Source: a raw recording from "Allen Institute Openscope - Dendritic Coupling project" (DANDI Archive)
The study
Two depths of a visual cortical area are imaged at once in awake, head-fixed mice, free to run on a wheel, to ask whether coupling between apical dendrites and cell bodies of pyramidal neurons depends on how well visual input matches predictions. Mice were habituated to Gabor-patch sequences and natural movies, whose patterns were violated in later sessions.

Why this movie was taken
It is one recording of many, not chosen for what it shows, with no pattern violations. Female mouse 641331 (Rbp4-Cre;Camk2a-tTA;Ai93, 162 days), posteromedial visual area (PM). Layer 5 pyramidal neurons express GCaMP6f (brighter when calcium rises with activity). Left: nominal depth 20 µm, aimed at apical dendrites; right: 366 µm, aimed at cell bodies. A bright cell can ghost at the same spot in the other panel. Blank screen 0-9.8 s, then Gabor sequences ('rotate' block; four 0.3 s images, 0.3 s blank, every 1.5 s) to 39.6 s. Mean running speed is 0-2 cm/s. 135 frames, about 0.29 s apart; motion-corrected, 2 raw frames averaged, smoothed, 3-frame running mean, so fast events are blurred. Contrast is fixed, set separately per panel. Scale not recorded.

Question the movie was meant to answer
Does fluorescence change in either plane over the clip, where and when, and is there any relation to the screen, running or the other plane?

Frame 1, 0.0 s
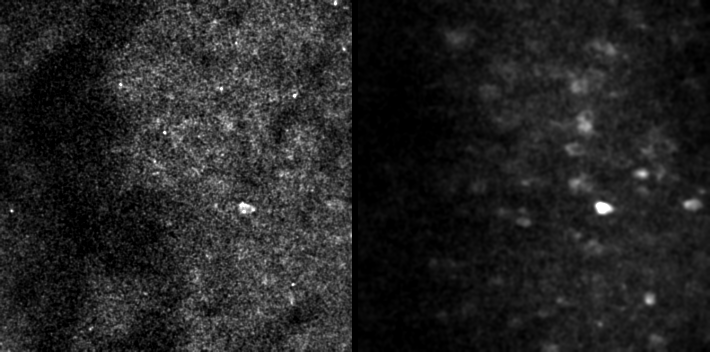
The circuit here is made of layer 5 pyramidal neurons in the posteromedial visual area, each with a cell body in the deep plane and an apical dendrite that climbs to branch in a tuft near the brain surface. In other work, the soma integrates mainly basal and perisomatic input while the tuft receives much of the feedback from higher areas; back-propagating spikes and dendritic calcium spikes can link the two. GCaMP6f reports the calcium that enters during such events. The recording can test whether this activity changes as the blank screen gives way to expected Gabor sequences in a nearly stationary mouse.

The screen is blank now, so any activity is spontaneous. Most deep somata are dim, and some form rings because the indicator is largely excluded from the nucleus. One soma is saturated and filled throughout; it may be firing strongly, or it may carry high calcium or excess indicator persistently, which a single frame cannot decide. The matching bright patch in the superficial plane is probably its ghost, not a dendrite. Elsewhere that plane holds diffuse neuropil and small puncta, possibly tuft cross-sections. The dark territory on one side of both planes probably lies under a surface vessel that blocks light.

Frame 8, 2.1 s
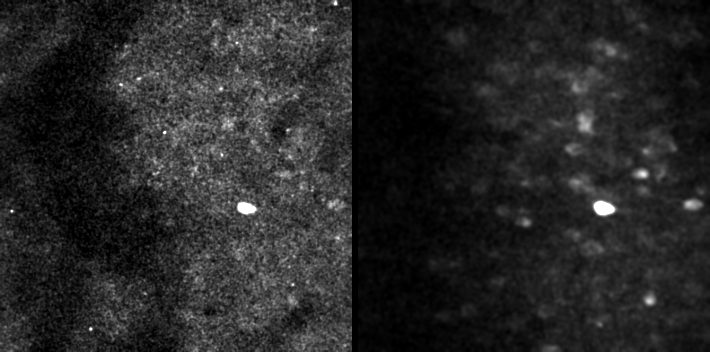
The brightest layer 5 neuron fires a strong spontaneous burst, with the screen still blank. Its soma is already saturated in the deep plane, so the rise shows best in its superficial twin, which goes from mottled to saturated between 0.6 and 1.2 s while the deep soma's clipped area widens. The identical outline and simultaneous rise fit a ghost, so this is not evidence of dendrite-soma coupling. The change also settles the earlier doubt: whatever its baseline, this cell's calcium is not merely fixed at a high level. It stays saturated to 2.1 s, probably through repeated spiking plus slow indicator decay, though clipping hides any decline.

A large, faint soma, far from this one, does the opposite, peaking near 0.6 s and fading by 1.2 s, so the cells are not simply rising and falling together. Most other somata hold steady. In the superficial plane a few puncta and short processes fade or appear individually, perhaps local tuft activity. The diffuse neuropil also brightens slowly in both planes, by roughly a tenth over these two seconds, so a weak shared rise, from cortical state or optics, underlies the separate events.

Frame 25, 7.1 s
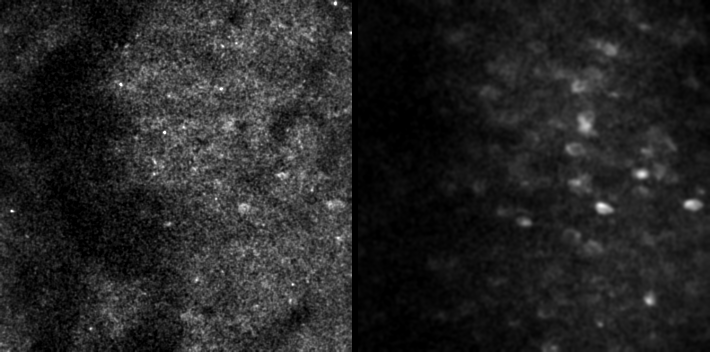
The brightest layer 5 neuron is recovering from its burst, its calcium falling over about five seconds while the screen stays blank. Its ghost is still largely saturated at 3.0 s, mottled by 3.8 s and only a faint patch by 7.1 s; the deep soma has dropped out of saturation too. Many neighbouring somata keep their brightness, which argues against a focus shift or bleaching. GCaMP6f usually decays faster than this after a few spikes, so firing probably tapered off, or a large calcium load is clearing slowly. The cell is now dimmer than at 0.0 s, so its calcium was probably already raised when the clip began.

Other neurons have brief, weaker events: three dim somata, one high in the central column, brighten near 3 s, a faint one in the dark territory near 3.8 s, one at the upper edge near 4.7 s, and one just below the brightest cell near 5.3 s. The diffuse neuropil in both planes crests near 3 s and then subsides. A row of superficial puncta appears at 5.0–5.3 s, perhaps one dendritic or axonal stretch; a nearby deep soma brightens at the same time, but one coincidence cannot make it the partner.

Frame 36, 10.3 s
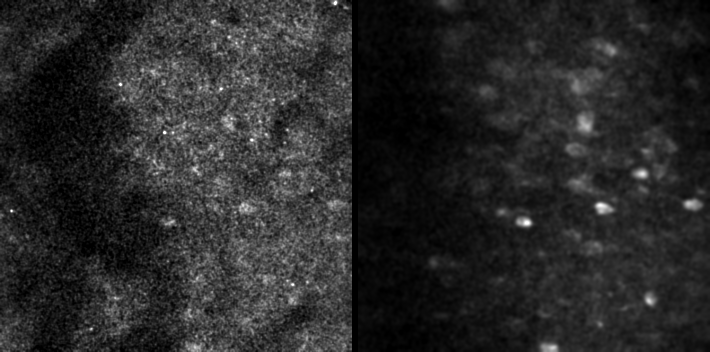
A small, scattered group of layer 5 neurons raises its calcium just as the Gabor sequence begins, possibly a response to stimulus onset. The population is quiet through the last of the blank, with most somata steady to 9.7 s. By 10.3 s, about half a second after onset, one dim soma to the side of the brightest cell flares strongly, as does one at the field's lower edge. A cell at the opposite edge and a faint one in the dark territory brighten more weakly. The brightest cell does not join in. Spontaneous events came earlier too, so the link needs repetition; sparse recruitment would fit orientation- and location-selective cells.

The surroundings change as well: the diffuse neuropil rises by roughly 5–10% in the superficial plane and somewhat more in the deep one, together. The mouse also averages 2 cm/s between 10 and 12 s, its fastest spell of the clip. In other work, locomotion engages a cholinergic signal that makes layer 5 neurons more responsive (PMC11281783), so arousal and the new stimulus cannot be separated here.

Superficial patches matching the two strongest somata brighten in step, again probably ghosts. A short process that brightened near 8.3 s, then faded, preceded the stimulus and has no evident somatic partner.

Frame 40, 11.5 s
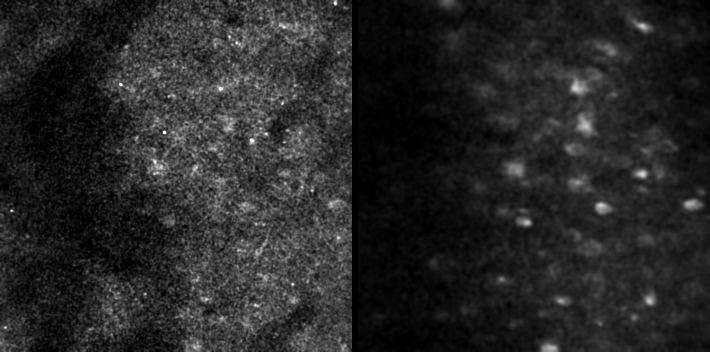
The activity passes from the first stimulus-onset responders to a different set of layer 5 neurons. The dim soma that flared beside the brightest cell stays high to 10.9 s, then drops quickly, plausible for GCaMP6f after a short burst; its superficial patch fades in step, supporting the ghost reading. The faint soma in the dark territory also fades, while the lower-edge cell peaks near 10.9 s and is dimming by 11.5 s.

Meanwhile a soma above the first responder and one high in the central column climb by 10.9 s, two smaller ones low in the field rise alongside them, and an elongated one near the upper edge joins by 11.2–11.5 s. Such staggered recruitment could reflect cells preferring different Gabor images, but the running mean blurs 0.3 s images together, and spontaneous firing remains possible. The diffuse neuropil of both planes crests near 10.6–10.9 s and then recedes while the mouse is still moving slowly, so arousal may add to the drive.

Several newcomers have superficial twins, probably ghosts, although fine bright strands within the largest may be real tuft processes. A thin oblique process appearing at 11.5 s has no matching soma and is a better candidate for dendritic or axonal activity.

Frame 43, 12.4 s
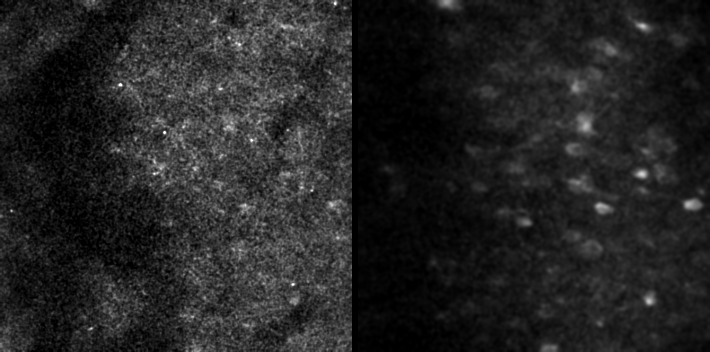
The second set of layer 5 neurons falls quiet almost as soon as it was recruited, while a few others take over. The soma that had climbed above the first responder drops sharply by 12.1 s, the upper central soma and two small ones low in the field fade, and the lower-edge cell declines. Meanwhile the elongated upper-edge soma peaks near 11.8 s, another at the opposite end of that edge climbs strongly by 12.1 s, and a very faint soma in the dark territory emerges. By the stated timing a second Gabor sequence began near 11.3 s, yet the early strong responders do not flare again, which weakens, without excluding, the reading of a repeatable onset response.

As the climbing soma fades, its superficial twin loses its diffuse glow but keeps bright spots and strands, so those are probably real processes beneath a ghost. The oblique process also fades by 12.4 s. The diffuse neuropil dims by about a tenth in both planes, and faint rings and thin processes emerge in the deep plane, perhaps dendrites filling with calcium, or structures uncovered as the background falls.

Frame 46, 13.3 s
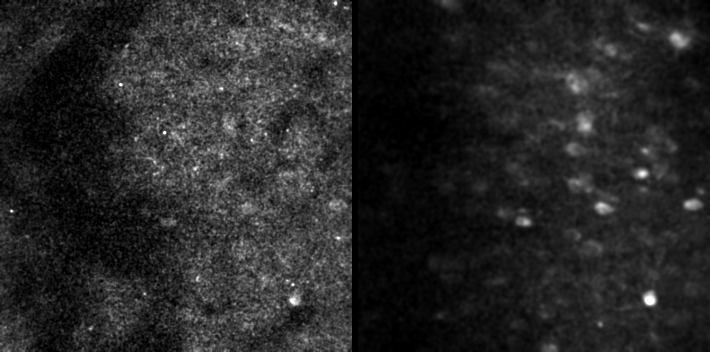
Another small group of layer 5 neurons raises its calcium as two upper-edge somata dim and the faint soma in the dark territory fades, so active cells keep changing. A compact soma low in the field jumps to saturation between 12.7 and 13.0 s, probably a spike burst. A previously faint soma near the upper corner starts up by 12.7 s and climbs through 13.3 s. The upper central soma, now ring-shaped, and the compact dark-side cell that flared at the first onset both begin rising only at 13.3 s. Most neighbours stay steady, so focus or gain change is unlikely to explain the rises.

By the stated timing, a third Gabor sequence starts near 12.8 s. The low and corner somata reach half their rise at or just before that moment, too early for a visual response to it. The dark-side cell follows the onset by about 0.4 s, as it did the first, so onset drive is plausible for it, although it skipped the second.

The superficial patch matching the low soma brightens in step, probably as a ghost. A faint line near the corner soma in the deep plane may be one of its dendrites filling with calcium.

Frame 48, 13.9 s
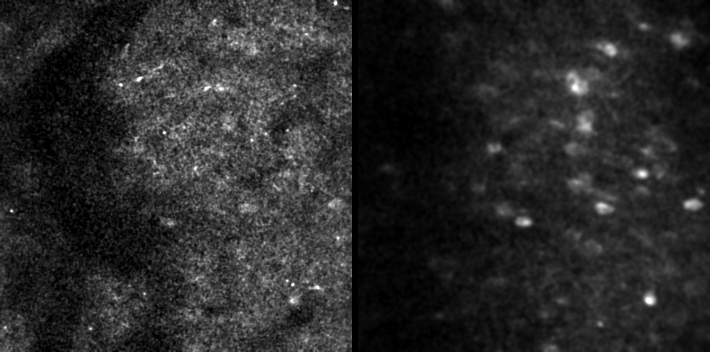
The active set of layer 5 neurons shifts again late in the third Gabor sequence, by the stated timing. The ring-shaped upper central soma climbs further by 13.6 s, mostly in its cytoplasm, and stays high at 13.9 s. The compact dark-side cell peaks too, while an upper-edge soma and one dim cell toward the dark territory brighten mainly at 13.9 s. The low soma that burst and the corner soma decline, consistent with brief firing followed by GCaMP6f decay. This staggering again suggests sparse selectivity, or spontaneous firing.

Several thin processes now light up in the superficial plane, one beside the low soma's fading ghost by 13.6 s and two roughly aligned upper segments at 13.9 s. Their fine, elongated shapes favour real dendrites or axons over ghosts; the aligned pair may be one branch crossing the focal plane. One segment overlies the ring-shaped soma, so its tuft could be involved, but ghosting may contribute there and a single coincidence cannot show coupling.

The processes light within a broad rise: diffuse neuropil in both planes is about a tenth brighter than near 12.4 s. Shared cortical activity, perhaps with the slow walking still recorded to 14 s, would fit, as could an optical change, so the strands need not be isolated events.

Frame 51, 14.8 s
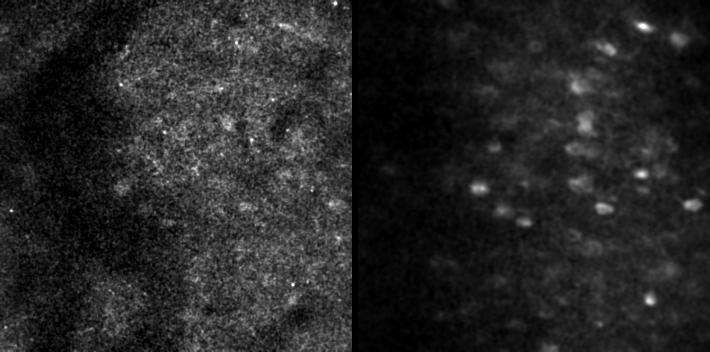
Two layer 5 neurons raise their calcium around the start of the fourth Gabor sequence, by the stated timing near 14.3 s, while the previous group quiets. The elongated upper-edge soma is already climbing at 14.2 s, before that onset, whereas a dim soma toward the dark territory starts by 14.5 s; both are strong at 14.8 s, probably from short spike bursts. Onset drive is therefore possible only for the second, and spontaneous firing remains open for both. A separate upper-edge soma nearer the middle peaks at 14.2–14.5 s and drops by 14.8 s. The ring-shaped upper central soma fades from 14.2 s, the compact dark-side cell is already down, and the dim cell recruited with it peaks at 14.2 s and halves by 14.8 s. Many neighbours hold steady.

The dark-side newcomer gains a rounded superficial twin, probably a ghost. The elongated soma's counterpart extends into an oblique streak beyond its outline, so a real process may overlap a ghost there. The two aligned superficial segments are brightest near 14.2 s and fade together by 14.8 s, consistent with one branch. The segment over the ring-shaped soma fades roughly with it, but the other, with no soma beneath, does too, so specific dendrite-soma coupling is not shown.

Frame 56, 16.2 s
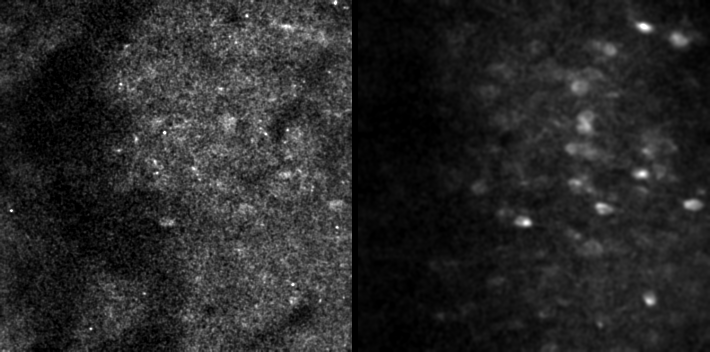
The active set of layer 5 neurons turns over again between the fourth and fifth Gabor sequences. The recently recruited dark-side soma stays bright to 15.4 s, drops sharply at 15.6 s and is faint by 16.2 s, as expected of GCaMP6f once a short burst ends. The upper-corner soma climbs from 15.1 s, peaks near 15.4–15.6 s and eases off, while its elongated neighbour brightens further to about 15.9 s, perhaps through continued spiking. The compact dark-side cell that responded at the first onset then jumps at 16.2 s, about 0.4 s after the expected fifth onset. It rose with a similar delay in the first and third sequences but not in the second or fourth, so stimulus drive is plausible but unreliable. The corner cell also rose in the third sequence, but at a different latency, so it shows no fixed response.

The superficial twins of the fading and newly active somata follow them, supporting ghosting. The oblique streak's far end matches the corner soma and is strongest near its peak, so I would treat more of that streak as ghost than before. Short strands sharpening mid-plane from 15.6 s, and scattered puncta by 16.2 s, may be local tuft or axonal activity.

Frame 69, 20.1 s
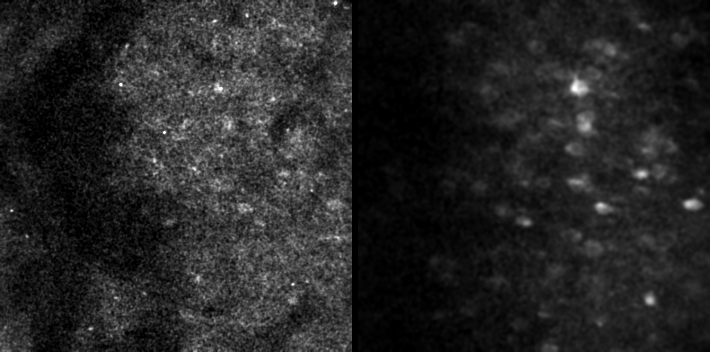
The layer 5 population settles into a quieter state through the sixth and seventh Gabor sequences, which by the stated timing begin near 17.3 and 18.8 s. The compact dark-side neuron that jumped at 16.2 s saturates by 16.8 s, falls, rises again slightly near 18.3 s and is dim by 19.5 s, suggesting a burst followed by a little further spiking. Its superficial twin follows, as a ghost would. The elongated upper-edge and corner somata mostly fade by 17.4–18.3 s, the former with a small rebound near 19.2 s. Two faint somata brighten briefly near 17.4 s, when diffuse neuropil in both planes crests again, but neither onset recruits a strong group, which weakens a general onset response.

Then, between 19.5 and 20.1 s, the upper central soma that was active in the third sequence flares late in the seventh, so late-image drive or spontaneous firing is possible. A short extension from it may be a proximal dendrite; the matching superficial spot is probably a ghost.

A branching superficial strand beside the dark territory lights by 16.5 s, while the compact dark-side neuron saturates, and is gone by 17.4 s. It lies well away from that soma's ghost, with no bright soma beneath, so it could be a tuft branch of that neuron or an unrelated neurite; one coincidence cannot decide.

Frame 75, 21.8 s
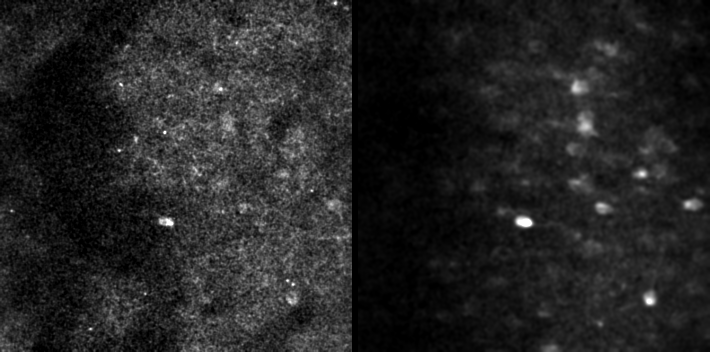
Three layer 5 neurons raise their calcium in turn during the eighth Gabor sequence, expected near 20.3 s. The upper central soma, already rising before that onset, saturates by 20.7 s and fades steadily to 21.8 s, so onset cannot have started its event. The aligned superficial strands that lit during its third-sequence rise stay dark this time, which argues against their being its tuft. The lower soma of the close pair beneath it climbs from 20.7 s, peaks near 21.0–21.3 s and declines, while its partner changes little. The compact dark-side neuron starts up again at 21.3 s and saturates by 21.8 s, probably from a spike burst. This rise comes about 1.1 s after onset, unlike its earlier delays near 0.4 s, so it does not follow the sequence in one fixed way.

Superficial patches at the first and third somata's positions follow them closely, as ghosts would. More telling, two spots of the superficial strand seen at 16.5 s relight from 21.6 s as the dark-side neuron again saturates. They lie away from its ghost, with no bright soma beneath, making them the best candidate so far for its tuft. A faint thin line leaves that soma in the deep plane from 21.6 s, possibly a dendrite filling with calcium along with its cell body.

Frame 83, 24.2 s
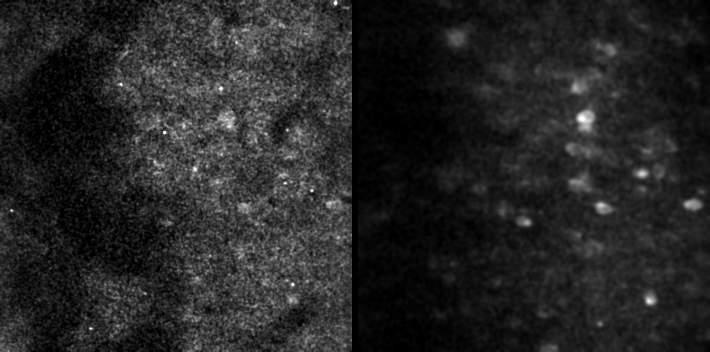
Calcium activity passes between single layer 5 neurons across the ninth and tenth Gabor sequences, expected near 21.8 and 23.3 s. The compact dark-side neuron stays saturated to 22.1 s and drops markedly by 22.7 s; the superficial strand spots that lit with it are down by 22.4 s. As it falls, the compact soma low in the field, already rising at 21.8 s, saturates at 22.1–22.7 s, then fades. This is the cell that burst near the third onset, but again its rise coincides with the expected onset rather than following it, which leaves no time for a visual response.

A large, diffuse soma in the dark territory emerges by 23.0 s, peaks near 23.6 s and is fading by 24.2 s; it starts before the tenth onset. It is probably the faint soma that was active as the clip began. The upper cell of the central close pair, quiet when its partner fired earlier, climbs from 23.9 s and is strong at 24.2 s, probably spiking independently.

Superficial patches track the compact somata and the pair, probably as ghosts, while the diffuse neuropil of both planes sinks to its lowest level near 23.3 s. A thin superficial process near the diffuse soma becomes clearer from 22.7–23.3 s, but it lies beside that soma's position, so it may be a real neurite of unknown origin.

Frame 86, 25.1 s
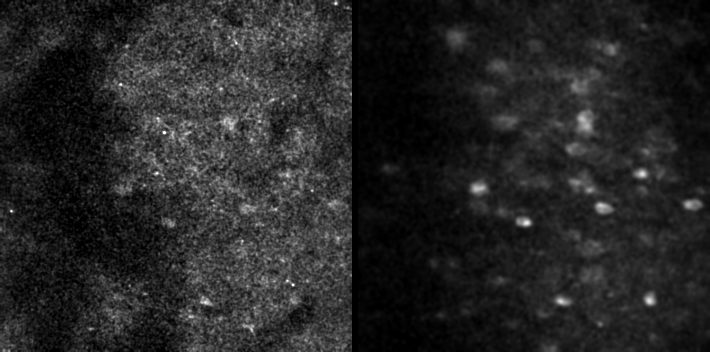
Three layer 5 neurons raise their calcium as the tenth Gabor sequence ends: a soma at the edge of the dark territory, a compact one low in the field, and, more slowly, the compact dark-side neuron. The first two start up by 24.5 s, are strong by 24.8 s and stay high at 25.1 s, probably after short spike bursts; the third is still climbing at 25.1 s. Since the eleventh sequence is expected only near 24.8 s, and the running mean advances a rise by about one frame at most, drive from late images or spontaneous firing fits better than an onset response. The recorded running is slight, averaging 1 cm/s over 24–26 s.

The upper cell of the central close pair fades by 25.1 s while its partner stays level, so the two remain separately active, though their overlapping light limits this. Two diffuse somata toward the dark side also emerge by 24.8 s, while many others hold steady.

The low soma gains a sharp superficial twin and the dark-edge soma a faint one, both probably ghosts. A tiny superficial process near the lower edge appears at 25.1 s with no soma brightening beneath it, so it may be a real neurite.

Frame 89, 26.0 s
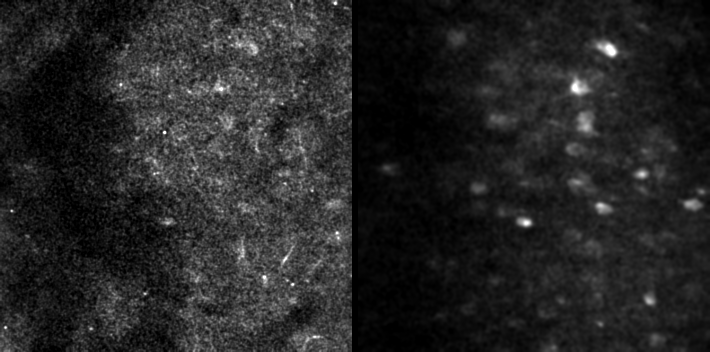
Two upper layer 5 neurons raise their calcium in quick succession late in the eleventh Gabor sequence, probably from short spike bursts. The upper-edge soma that last brightened at 13.9 s jumps at 25.7 s and the upper central soma at 26.0 s, about 0.9 and 1.2 s after the expected onset, so late-image drive or spontaneous firing fits better than an onset response. The upper-edge cell had a similar delay in the third sequence. The compact dark-side neuron peaks near 25.7 s and is still bright at 26.0 s, while the low soma has faded by 25.7 s and the dark-edge soma declines mainly from then.

Both newly active upper somata gain matching superficial patches, probably ghosts. More interesting are several thin superficial processes that emerge from 25.7 s and sharpen by 26.0 s, including two short strands low in the field and a curved one at the lower edge, with no soma brightening beneath. A short strand at the upper edge, clear of any ghost, lights together with the upper-edge soma, so it might belong to that cell. The processes may be tuft branches or axons active together, but a slight focus shift could also reveal scattered processes at once.

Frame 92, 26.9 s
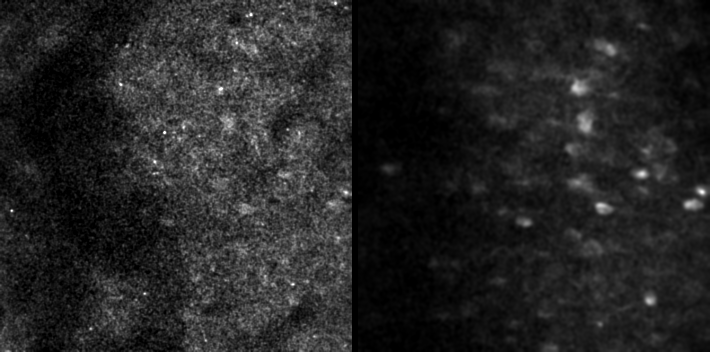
The two upper layer 5 neurons end their bursts at different times, while a small soma at the field edge opposite the dark territory becomes active. The upper-edge soma stays bright to 26.3 s and drops sharply by 26.6 s, whereas the upper central soma holds until 26.6 s and then dims, probably because its firing lasted longer. The newcomer, faintly visible at 26.0 s, climbs by 26.3 s and is very bright from 26.6 s. The twelfth Gabor sequence is expected near 26.3 s, but this cell is halfway up before then, so that onset did not start its rise. A matching superficial spot appears with it, probably a ghost. The compact dark-side neuron fades to baseline.

The thin superficial processes persist to 26.3 s and are mostly lost by 26.9 s, the curved one last. Their brief life fits transient calcium in tuft branches or axons. The short upper-edge strand goes dark by 26.6 s, just as the upper-edge soma drops, strengthening their possible pairing. A faint soma deep in the dark territory peaks near 26.6 s while other diffuse ones keep dimming; such mixed changes argue against one simple focus shift, though drift could still contribute.

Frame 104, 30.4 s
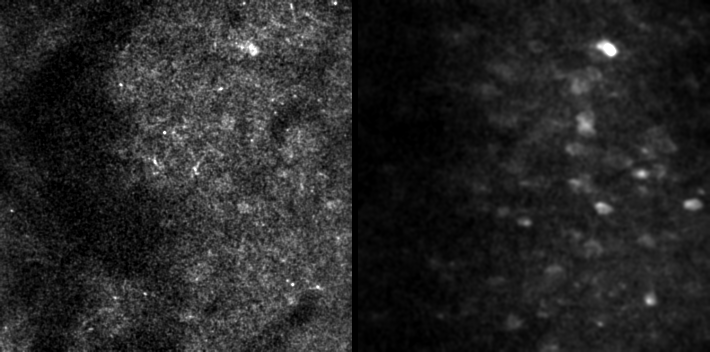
The layer 5 population goes quiet across the thirteenth Gabor sequence, expected near 27.8 s, then one familiar cell fires again. The small field-edge soma dims by 27.5 s and is nearly gone by 28.0 s, while the upper central soma keeps fading. The upper-edge soma stays low to 29.8 s, then saturates by 30.4 s, probably from a spike burst. Its rise comes about 1 s after the fourteenth onset, close to its delays in the third and eleventh sequences, so tuning to a late image is possible; its silence in most sequences argues against a reliable response. Its superficial twin is probably a ghost.

The short superficial strand at the upper edge relights at 30.4 s with this burst, as it did with the last one, and lies clear of the ghost. It is therefore a candidate tuft branch of this neuron, although it stayed dark during the cell's third-sequence burst.

Other neurites are active more independently. A deep process reaching toward the low compact soma peaks near 28.6 s with only a slight somatic rise, yet was dark when that soma saturated at 22.4 s, so it may belong to another cell. Two branching superficial strands beside the dark territory light together by 29.8 s with no bright soma beneath, perhaps tuft branches of one neuron.

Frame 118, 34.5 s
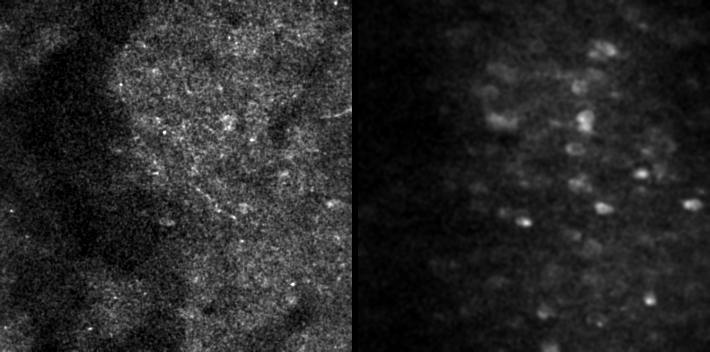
The layer 5 population quiets after the upper-edge neuron's burst, then a scattered group raises its calcium after the seventeenth Gabor sequence begins, near 33.8 s by the stated timing. The upper-edge soma is still saturated at 31.0 s and fades over about three seconds, as expected when firing stops and calcium clears; its ghost follows. A few dim somata brighten near 31.0 s and one beside the dark territory at 31.9 s, each briefly. From 32.5 to 34.0 s the somata are nearly silent although a sixteenth onset falls near 32.3 s, apart from one dim cell near 33 s; the diffuse neuropil crests then in both planes.

By 34.5 s the compact dark-side neuron, another compact soma low in the field, a diffuse dark-side soma and the upper cell of the central pair are rising. The compact dark-side neuron follows onset by about 0.4 s, a delay seen in some of its earlier events. Stimulus drive is possible, but the weak response to the previous onset argues against a general one.

The upper-edge superficial strand stays bright to 31.0 s and is nearly gone by 31.3 s, well before its candidate soma fades. At 34.5 s a long beaded process and another at the field edge appear with no brightening soma beneath; they may be active axons or tuft branches, though a slight focus shift could contribute.

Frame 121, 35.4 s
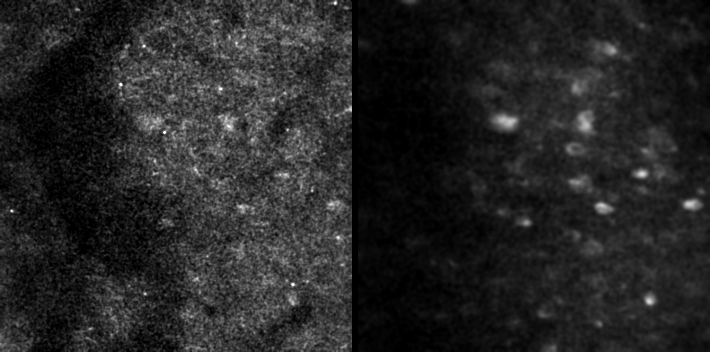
One layer 5 neuron strengthens its response while the rest of the recently active group quiets. The diffuse dark-side soma keeps climbing after 34.5 s, is brightest near 35.1 s and still strong at 35.4 s, probably from continued spiking late in the seventeenth sequence. Late-image drive is possible, but its rise began among other scattered events, so spontaneous firing remains open. A broad superficial patch grows at the same position by 35.1 s, probably its ghost. The compact dark-side neuron below it dims by 35.1 s; the upper cell of the central pair holds to 35.1 s and fades by 35.4 s, as do fainter somata low in the field, while another emerges at the upper edge.

The superficial processes follow two time courses: the beaded one weakens at 34.8 s and is lost by 35.1 s, whereas the field-edge process and a short one near the dark territory rise together, peak at 34.8–35.1 s and are fading at 35.4 s. This staggering favours calcium transients over a single focus shift. The later two keep step with the diffuse soma, so they could share its activity, but they are seen with it only once and may simply be active axons or other cells' tufts.

